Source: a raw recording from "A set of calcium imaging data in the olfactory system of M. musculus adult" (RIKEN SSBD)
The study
In vivo two-photon GCaMP imaging of the adult mouse olfactory system (sensory neuron cell bodies, their axon terminals in glomeruli, and mitral/tufted cells), comparing activity during nasal airflow and during odors at several dilutions.

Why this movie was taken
It is one trial of a concentration series that also includes blank and valeraldehyde-mixture trials. A living, tracheotomized mouse expresses the calcium sensor GCaMP3 in olfactory bulb mitral/tufted cells (dendrites in glomeruli, inferred). The odor is a mixture containing benzaldehyde, 1:900 (inferred from the file label; proportions unknown). Artificial sniffing is one cycle per 0.6 s (inferred). Odor timing is not recorded; onset near 55 s is inferred from signals in sampled trials of the series, and offset is unknown. Both panels show the same 509 x 24 µm strip, 0.66 µm per pixel. Top, gray: fluorescence, lightly smoothed. Bottom: dF/F against the mean of 48-53 s, 4 µm blur; black no change, red +30%, yellow +80%, white +150% or more, blue -25%, cyan -50%. The 207 frames, 0.106 s apart (each the mean of 3 scans), cover 48.0-69.8 s of a 73 s recording. Motion, bleaching and detector offset are uncorrected.

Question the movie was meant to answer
Does mitral/tufted cell calcium change during this trial, and if so where, when and in which direction?

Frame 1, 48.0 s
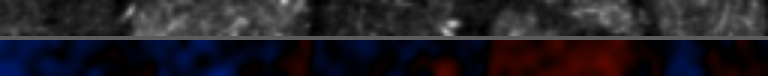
The strip crosses the glomerular layer of a living olfactory bulb, where each glomerulus gathers axons of sensory neurons that, in general, share one odorant receptor. Those axons release glutamate onto the apical dendritic tufts of mitral and tufted cells, while periglomerular and short-axon cells feed inhibition back within and between glomeruli. GCaMP3 in the mitral/tufted cells reports calcium entering their dendrites through synaptic receptors and voltage-gated channels, so fluorescence can rise with excitation or fall when ongoing activity is suppressed. Textured patches of neuropil, roughly 100 µm across and parted by dark gaps, fit several neighbouring glomeruli.

Because the mouse breathes through a tracheal tube, artificial sniffs set its nasal airflow. In other work, airflow alone activates sensory axons in about half of glomeruli (PMC13116878), so the benzaldehyde-containing mixture will probably arrive on top of an already active circuit.

Now, about 7 s before the inferred odor onset, the tufts are only weakly active and not uniform. Most stay within a few percent of their 48–53 s mean, whereas a pair of patches right of centre is modestly higher, about 5–10%, across its whole width and with a sharp edge at the neighbouring gap. That shared rise suggests glomerulus-wide, possibly sniff-driven or spontaneous activity, though one frame cannot exclude motion or slow drift.

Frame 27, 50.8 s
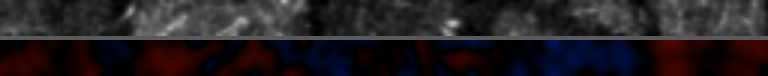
The mitral/tufted tufts are cycling glomerulus by glomerulus before the inferred odor onset, with a 0.6 s period that fits the artificial sniffs. The pair of patches right of centre swings about 10% to either side of its mean, peaking near 48.5, 49.1, 49.7 and 50.3 s with a trough between each peak. The large bright glomerulus left of centre swings slightly less and peaks a little earlier, by roughly 0.07 s. The far-right tufts run nearly opposite the pair, high at 48.8, 49.5, 50.0 and 50.6 s, while the far-left tufts and the dim central neuropil carry a weaker rhythm of a few percent.

Airflow-sensitive sensory neurons probably drive this rhythm, with input strength and local inhibition setting each glomerulus's timing. A trial without odor shows the same rhythm in the large glomerulus and far-right tufts, so it needs no odor, although the pair cycles only weakly there. Timing is nearly constant within a glomerulus and jumps at its border, and the tissue barely moves sideways with the sniffs, which argues against uniform brightness change or lateral motion; axial motion could still contribute. No sustained response has appeared.

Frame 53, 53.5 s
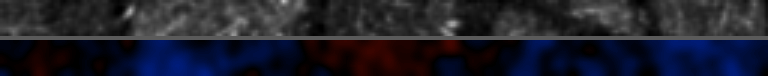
Sniff-linked calcium cycling continues in the mitral/tufted tufts, with no sustained response yet. The pair right of centre peaks about 7–10% above its mean at 51.5, 52.1, 52.7 and 53.3 s and falls about as far below it in between. The large glomerulus left of centre keeps nearly the same beat, swinging from about -8% to +7% and peaking at or just before the pair. The dim central neuropil moves oppositely by only 3–4%, dipping when the pair peaks, and the far-left tufts peak in the pair's troughs, at 51.3, 51.9, 52.6 and 53.1 s.

Different delays of airflow-driven input, shaped by local inhibition, probably set these phases, although breathing-independent tissue motion at the sniff rhythm is not excluded. The dips are therefore best read as troughs between bursts of calcium entry, not as odor-evoked suppression.

The far-right tufts still dip as the pair peaks, but from about 52 s they also drift down: their peaks fall from about +8% to baseline and their troughs deepen to about -10%. This decline precedes the inferred odor, so slow changes in airflow drive or focus are more likely causes.

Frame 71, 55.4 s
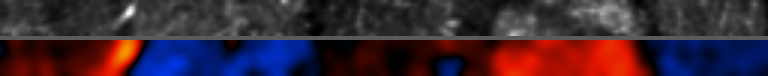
The odor response has probably begun: selected mitral/tufted tufts now take in calcium beyond their sniff rhythm. A slender process bordering the large glomerulus left of centre leads, jumping from baseline to about +35–40% by 55.3 s. The pair of patches right of centre alternated between modest peaks (53.9, 54.5, 55.1 s) and troughs (54.2, 54.8 s), but climbs to about +25% at 55.4 s, when the cycle predicted a trough. Odor-activated sensory axons probably drive both through glutamate.

The large glomerulus makes only a weak peak near 55.0 s, then drops to about -13%, deeper than its recent troughs. This may be early suppression by local inhibitory neurons or weaker airflow-driven input; one cycle cannot decide, but the same glomerulus also falls 10–15% during a ninefold weaker mixture, which favours an odor-linked decrease. Opposite changes with stable outlines argue against global brightness drift.

The far-right tufts were already low by 53.5 s, so their decrease is not clearly odor-evoked. Their deepest dips, about -13 to -16% at 54.5 and 55.1 s, coincide with the pair's peaks, keeping the opposite phase.

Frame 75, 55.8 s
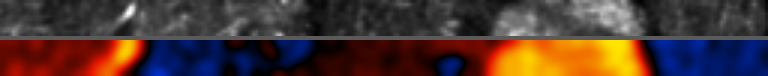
The mitral/tufted tufts of the pair right of centre are now strongly excited. Their calcium signal climbs from about +25% to +70% by 55.6–55.7 s, then eases to about +60% at 55.8 s. Both bright patches and the dimmer neuropil between them rise together up to a sharp outer edge, suggesting shared sensory input, perhaps to a single glomerulus. Odor-driven glutamate release probably arrives as a sniff-timed burst, with this easing as the first decay after it.

The large glomerulus left of centre stays about 15% below baseline through 55.7 s, when its cycle predicted a peak, and recovers to about -5% at 55.8 s. A clearly missed peak strengthens the case for suppression, probably by inhibition from driven neighbours, though weaker airflow input remains possible. The small process beside the central neuropil dips by about 10% at the same time, so it may share the large glomerulus's input. The process at the large glomerulus's border holds near +40% and then reaches about +50%, so it follows different timing. The far-left tufts rise to about +15%, while the central neuropil stays near baseline and the far-right tufts stay about 10% low.

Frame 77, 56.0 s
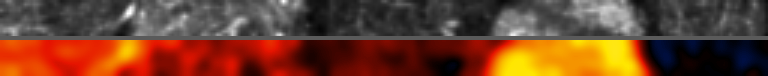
The odor response is spreading to mitral/tufted tufts beyond the pair right of centre. The far-left tufts climb steadily from about +15% to +35–40%, above their earlier rhythm, and the large glomerulus left of centre goes from about -15% at 55.7 s to +20% within 0.3 s. Weaker or slower sensory input, or release from early inhibition, could explain these later rises. The large glomerulus gains calcium when its old cycle predicted a trough, so the suppression proposed earlier was brief at most, and a delayed sniff phase fits too.

The pair barely decays before rising again to about +65–70%. A new sniff burst is probably adding to calcium not yet cleared, helped by GCaMP3's slow decay.

The far-right tufts only return to near baseline, at a time that fits their opposite-phase rhythm, so this need not be odor excitation. The central neuropil gains about 10%; it does the same at this time in a trial without odor, so a change in the air stream rather than the odor may drive it. Outlines hold steady, which argues against uniform brightening, although local axial motion remains possible.

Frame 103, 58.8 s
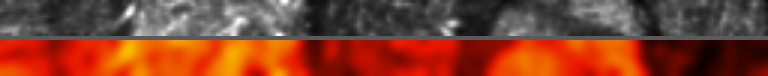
The odor response now shifts between glomeruli, as the early responder weakens while a later one strengthens. Mitral/tufted tufts in the pair right of centre peak near +75% at 56.3 and 56.9 s, then step down with each sniff, to peaks of about +67%, +60% and +50%, with troughs falling from about +55% to +35%. The large glomerulus left of centre builds over the same sniffs to peaks of about +70–75% at 57.8–58.5 s, and the far-left tufts cycle between about +30% and +55%.

At matched points of the sniff cycle (56.0, 57.8, 58.4 s), the pair declines stepwise while the large glomerulus gains, so sniff timing alone does not explain the exchange. Receptor adaptation or growing inhibition of sensory terminals could weaken the pair; slower odor recruitment or released inhibition could strengthen the other. The large glomerulus's highest values fall in its old trough phase, supporting a shifted sniff phase: it now peaks nearly opposite the pair.

At 58.8 s the large glomerulus is in a trough near +45–50% as the pair is just past its peak, consistent with continuing sniff modulation. The central neuropil reaches about +20–25%, beyond its rise in a trial without odor. The small process beside it peaks near +40%, in step with the large glomerulus rather than with its neighbour. The far-right tufts stay modestly raised, by about 5–15%.

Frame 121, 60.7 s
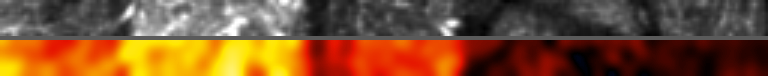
The mitral/tufted population has largely handed the response over: the early-responding pair right of centre loses most of its calcium elevation while the large glomerulus left of centre stays strongly active. The pair declines sniff by sniff, its peaks falling from about +40% to +27% and its troughs to near +8% at 60.7 s. The large glomerulus swings between roughly +45% and +85%, and the far-left tufts keep cycling between about +30% and +55%. Odor removal alone would not readily explain this selective loss, so receptor adaptation or inhibition onto the pair is more likely. With a ninefold weaker mixture the same pair brightens more and does not fade in this period, which fits an odor-strength-dependent brake; in other work, nearly half of mitral/tufted glomeruli respond less above some concentration, probably through inhibition (PMC11908152). The pair's continuing peaks, as at 60.4 s, suggest sniff-timed input still arrives. It touches baseline only in its troughs, without clear suppression below it.

The central neuropil responds more strongly, its peaks growing from about +28% to +33%. It is high at 59.4–59.6, 60.1 and 60.7 s, when the pair dips, preserving their opposite timing. The small process beside it peaks near +50% at 59.7 and 60.3 s with the large glomerulus, so it probably shares that glomerulus's input. The far-right tufts stay only slightly raised.

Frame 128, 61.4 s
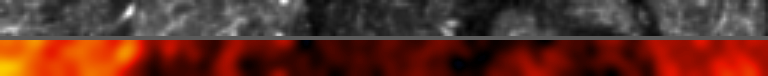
The large glomerulus left of centre abruptly loses its odor response: its mitral/tufted tufts hold about +80–85% through 60.9 s, then fall to +50% at 61.1 s and +10–15% by 61.4 s. This is far below its recent troughs near +45%, so one ordinary sniff cycle does not explain it. Excitatory input has probably largely stopped, with the fall reflecting calcium clearance and GCaMP3 unbinding. The end of odor delivery is the likeliest cause: responses in other odor trials of this series also begin to end at about 61–62 s. Strong inhibition could still add to it.

The central neuropil gives only a weak peak, near +17% at 61.2 s, then approaches baseline, and the small process beside it collapses from about +50% along with the large glomerulus, favouring a shared loss of drive. Yet far-left tufts dip and return to about +45–50%, and the process bordering the large glomerulus stays near +50%, so some input or lingering odor persists.

The far-right tufts now rise to about +25%, their strongest increase so far, possibly through release from inhibition or an odor-off response. The pair fluctuates weakly, between about +20% and +5%. Stable outlines argue against large lateral motion.

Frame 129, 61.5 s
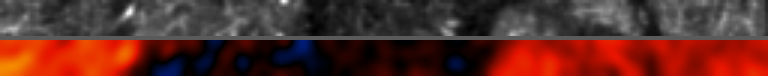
The mitral/tufted tufts of the pair right of centre are excited again just as the large glomerulus left of centre finishes losing its response. In about 0.1 s the pair climbs from roughly +10% to +25%, across both patches and the neuropil between them, with the same sharp outer edge as at onset. Such a fast, shared rise suggests a fresh burst of glutamate from sensory axons. Its timing fits two sniff cycles after the 60.4 s peak, and it already matches or exceeds the last few peaks, so lingering odor, recovery from adaptation or release from inhibition may be boosting it.

The large glomerulus reaches baseline, with only scattered spots slightly below, so calcium clearance explains this better than clear suppression. The far-left tufts and bordering process ease to about +40%, and the far-right tufts hold near +25%. These slower declines leave room for some odor lingering after delivery ends. Opposite changes with steady outlines argue against uniform drift, though uneven axial motion could contribute.

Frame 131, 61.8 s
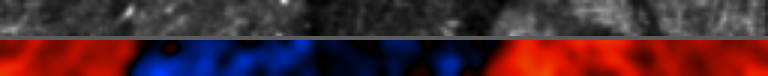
The mitral/tufted tufts of the large glomerulus left of centre now fall below their pre-odor calcium level, while the pair right of centre stays excited. The large glomerulus passes from near baseline to roughly 10% below it by 61.8 s. Clearance of odor-evoked calcium alone would stop at baseline, so ongoing airflow-driven calcium entry has probably also dropped. Local inhibition, sensory adaptation or an ordinary sniff trough could do this. The depth resembles the pre-odor troughs, so lasting suppression is not yet shown.

The central neuropil slips only slightly below baseline, whereas the small process beside it falls with the large glomerulus to about -12%. The pair reaches about +35% at 61.7 s and eases only to about +28%, fitting a sniff-timed burst followed by GCaMP3 decay. The far-left tufts decline to about +20% and the bordering process to about +15%, suggesting their drive is waning too, whereas the far-right tufts hold near +20%. These diverging signals, with outlines steady, argue against uniform dimming, though local axial motion remains possible.

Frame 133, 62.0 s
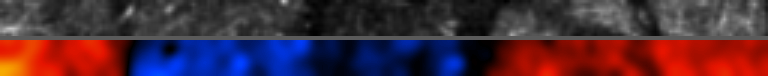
The far-left mitral/tufted tufts regain calcium as the pair right of centre loses it, so sensory drive is not simply ending across the strip. The far-left tufts recover from about +20% to +30–35%, and to about +55% in their outermost part, probably on a new sniff-timed burst. The process bordering the large glomerulus instead falls to baseline, so the drive they seemed to share at 61.4 s has separated.

The pair drops from about +28% to +18% within 0.1 s, then changes little. The same rate of fall recurs in its ordinary sniff cycles, so a pause in glutamate release with calcium clearance is enough to explain it; GCaMP3 itself can decay with a time of about 0.2 s in other cells (PMC4630588).

The large glomerulus stays about 15% below baseline, and the central neuropil dips slightly too. Reduced ongoing input or local inhibition fits, but the sniff cycle also allows a trough here, so lasting suppression remains unproven. Far-right tufts firm slightly to about +25%, outlasting a brief rebound.

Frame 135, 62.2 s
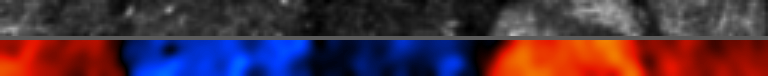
The mitral/tufted tufts of the pair right of centre fire another calcium burst, climbing from about +18% at 62.0 s to +30% at 62.1 s and about +40% at 62.2 s, through both patches and the neuropil between them. This comes roughly one sniff cycle after the 61.5–61.7 s rise and is larger, so sniff-timed sensory glutamate probably still arrives and gains effect as adaptation or inhibition lifts. It may be driven by lingering odor or by airflow alone.

The far-right tufts fall from +25% to about +20%, fitting their different sniff phase, and the far-left tufts lose the surge seen at 62.0 s.

The large glomerulus left of centre deepens to about 20% below baseline, after nearly a full cycle without a rebound. An ordinary trough now explains it less well, favouring suppression by local inhibition or loss of airflow-driven input. These opposed changes, with steady outlines, argue against uniform brightness drift, though uneven axial motion remains possible.

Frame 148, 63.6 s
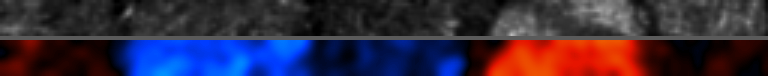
The large glomerulus left of centre is now held in lasting suppression: its mitral/tufted tufts stay about 25% below baseline through 63.6 s, more than two sniff cycles without a rebound. This removes the ordinary-trough reading left open earlier. The small process beside the central neuropil, which had responded in step with it, sits about 17–20% low, and the bordering process sinks to about -15%, so tufts that responded strongly are now suppressed together. The pair right of centre still pulses, peaking near +42–45% at 62.2, 62.8 and 63.5 s with dips to about +20% between, so sniff-timed drive evidently continues. Airflow failure is thus an unlikely cause. Local inhibition or adaptation of this glomerulus's own sensory axons is more probable, though slow axial drift could deepen the dip. A trial without odor shows no such drop.

The pair's bursts have stopped growing, suggesting that its recovery has levelled off. The far-left tufts surge again at 62.6 s, one cycle after 62.0 s and opposite the pair, then wane to about +5–10%. The far-right tufts also peak at 62.6 s and subside to near baseline, so their late excitation is transient. The central neuropil stays about 5–10% low.

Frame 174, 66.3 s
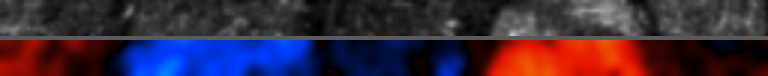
The mitral/tufted tufts of the large glomerulus left of centre stay switched off and have nearly lost their rhythm as well: they sit about 25% below baseline from 63.6 to 66.3 s, at every phase of the sniff cycle, with swings of only 1–2% where there were about 7% before the odor. Ongoing sniff-driven calcium entry has probably nearly ceased, through local inhibition or adaptation of its own sensory axons. Slow axial drift could deepen the dip but would not readily erase the rhythm in one glomerulus and spare its neighbours.

The pair right of centre pulses on with every 0.6 s sniff, from peaks of about +45% at 64.0 and 64.6 s to about +40% at 65.9 s, and troughs of about +20–25%. These swings of about 10% either side are hardly larger than before the odor. What differs is the level beneath them, still about 30% above the pre-odor mean, so lingering odor or maintained excitation fits better than a stronger response to each sniff.

In the pair's troughs, as at 65.0 s, the far-left tufts reach about +15% and the central neuropil nears baseline, preserving their offset timing. The far-right tufts cycle by about 5% around baseline, with no lasting change.

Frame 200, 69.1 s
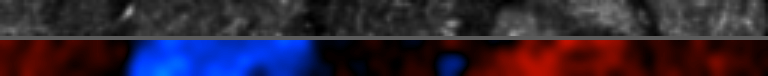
The mitral/tufted tufts carry an aftereffect that differs between glomeruli: one stays excited and rhythmic, another suppressed, and both are beginning to relax. The pair right of centre peaks near +35–40% at 66.4, 67.0, 67.7 and 68.1 s and falls to about +14–18% between, so the value near +15% at 69.1 s is a sniff trough. Yet its mean has slipped from about +30% to +24%, as expected if lingering odor or excitation is slowly clearing. Each sniff evidently still delivers glutamate, and even the troughs exceed the pre-odor mean.

The large glomerulus left of centre eases from about -25% to between -18% and -23%, and swings of about 2% reappear in step with the pair, so its sniff drive may be starting to return. The small process beside the central neuropil follows, rising from about -13% to -9%. Both had responded strongly, favouring recovery from adaptation of their sensory axons or from local inhibition. Bleaching would not produce a rise, though axial drift could contribute.

The central neuropil returns to about baseline in the pair's troughs and dips by about 5% at its peaks, so its low state at 63.6 s was not lasting. The far-right tufts dip about 10% at 67.7 s, as the pair peaks.

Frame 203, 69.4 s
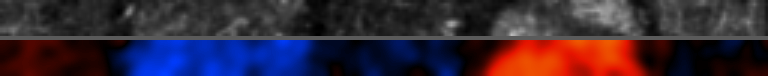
The mitral/tufted tufts of the pair right of centre fire another calcium burst, confirming that the low value at 69.1 s was a sniff-cycle trough. They stay near +12–15% through 69.2 s, then climb to about +25% at 69.3 s and +34% at 69.4 s, twelve 0.6 s cycles after the 62.2 s peak. The two patches and the neuropil between them rise together within one sharp outer edge, as tufts sharing one sensory input would. Sniff-timed sensory glutamate probably still drives this glomerulus, but the peak is lower than the +42–45% of 62–64 s, so its raised level is slowly fading even though each pulse keeps its size.

As the pair rises, the central neuropil slips from baseline to about 5% below it and the far-right tufts lose their slight elevation. Lateral inhibition or different airflow delays could set this opposition.

The large glomerulus left of centre eases from about -23% to -18% along with this burst. The step is small, but similar ones accompanied the pair's recent bursts, so a faint sniff rhythm has probably returned while the suppression itself persists.

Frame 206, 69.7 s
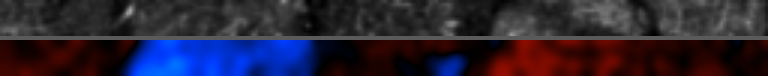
The mitral/tufted tufts of the pair right of centre end their latest sniff burst and drop into a trough: their calcium signal eases to about +31% at 69.5 s, then falls to +19% and +11% by 69.7 s. Both patches and the neuropil between them fall together. Glutamate release has probably paused between sniffs while calcium is cleared; a fall spread over several frames fits this better than an abrupt axial shift.

The central neuropil and far-right tufts cross from slightly below baseline to about +2–3%, again opposite the pair, while the far-left tufts regain a weak rise. The large glomerulus left of centre slips back from about -18% to -22% as the pair falls, consistent with a faint remaining sniff rhythm, and the small process beside the central neuropil also stays about 10% low.

As the movie ends, rhythm and suppression thus persist in separate glomeruli, both weaker than at 63–64 s. Persistent inhibition and sensory adaptation remain unresolved, and slow axial drift could still affect the depth of the decrease.

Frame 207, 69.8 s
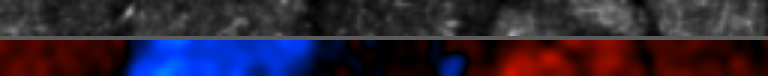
The mitral/tufted tufts of the pair right of centre are at the bottom of their sniff cycle and perhaps starting to refill with calcium. They edge up from about +11% to +14%, in both patches and the neuropil between them. The step is barely larger than frame-to-frame flicker, but the level is close to that at 69.2 s, one sniff cycle earlier, just before the last burst. The central neuropil slips from slightly raised to baseline, whereas the far-right tufts stay weakly raised. The large glomerulus left of centre remains about 22% low.

Mitral/tufted calcium therefore does change in this trial, differently in each glomerulus: the pair responds early, fades, then regains a raised level carrying sniff pulses of about their pre-odor size, while the large glomerulus responds later and then stays below baseline for about 8 s with only slight recovery. Receptor-specific sensory drive, adaptation and local inhibition probably combine here. Odor timing was not recorded, but the collapse near 61 s matches the end of responses in other odor trials, so what follows is probably after-odor activity.

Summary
In each glomerulus, sensory axons excite mitral/tufted dendrites while local interneurons inhibit both; GCaMP3 reports the resulting dendritic calcium. Before the inferred odor onset (48–55 s), the tufts cycled with the 0.6 s artificial sniffs, by up to about 10% either side of the mean and at different phases in different glomeruli. From 55.3–55.4 s a process bordering the large glomerulus and then the pair of patches right of centre rose, the pair reaching about +70% by 55.6–55.7 s. The large glomerulus left of centre first fell to about -15%, then built to peaks of about +70–75% by 57.8–58.4 s and +85% by 60.8 s, while far-left tufts also rose. The pair faded sniff by sniff to troughs near +8% by 60.7 s. The large glomerulus then lost its signal within about 0.5 s (60.9–61.4 s) and settled near -25%, easing only to about -20% by the end. The pair meanwhile regained a raised level with pulses between about +20% and +45%, sagging to +12–34% by the end. Differing sensory drive, adaptation and inhibition probably combine to produce this sequence.

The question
Yes, mitral/tufted calcium changes, in both directions and differently by glomerulus. The movie answers where, when and which direction clearly, but cause only partly. Compared with the weak cycling at 48.0 s, the frame at 56.0 s shows strong increases in the pair and far-left tufts, with little change centrally and at the far right. At 61.5 s the large glomerulus is back near baseline while tufts on both sides are raised; at 66.3 and 69.8 s it is clearly decreased while the pair stays raised. A blank trial keeps the sniff rhythm but lacks these large rises and falls, so airflow or bleaching alone does not explain them; only the early central rise, about 10–15%, also occurs in the blank. Responses in other odor trials likewise end at about 61–62 s, so odor probably lasted about 6 s. Uncorrected axial motion could alter the size of the late decrease, and because the detector offset is not removed, all percentages probably understate the changes.

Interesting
First, the large glomerulus loses baseline calcium and nearly all its rhythm after its response, while the pair keeps cycling. The small process beside the central neuropil rises and falls with it, so both may share one sensory input. This could mean adapted sensory axons or lasting local inhibition. I am fairly confident in the decrease, less in its cause. Imaging sensory terminals alongside mitral/tufted cells, with axial motion tracking and GABA receptor blockade, would test this.

Second, the pair fades during the odor and recovers as it probably ends, with pulses about as large as before onset on a level about 25–30% higher. In a ninefold weaker trial the same pair brightens more, does not fade during the odor and stays raised long afterward. This suggests a sensitive input braked by stronger odor, then lingering odor or excitation; nearly half of mitral/tufted glomeruli elsewhere respond less above some concentration (PMC11908152). Confidence in the recovery is high, in its mechanism low. Measuring odor at the nose and stopping airflow after odor would help.

Third, the central neuropil cycles opposite the pair throughout, already before odor, whereas the far-right tufts do so clearly only before it and the large glomerulus shifts to near opposition during it. Airflow delays or lateral inhibition could set these phases, and odor can evidently reset them. Confidence in the phases is high, in the cause moderate to low. Recorded airflow, altered sniff rates and interneuron silencing would help distinguish them.

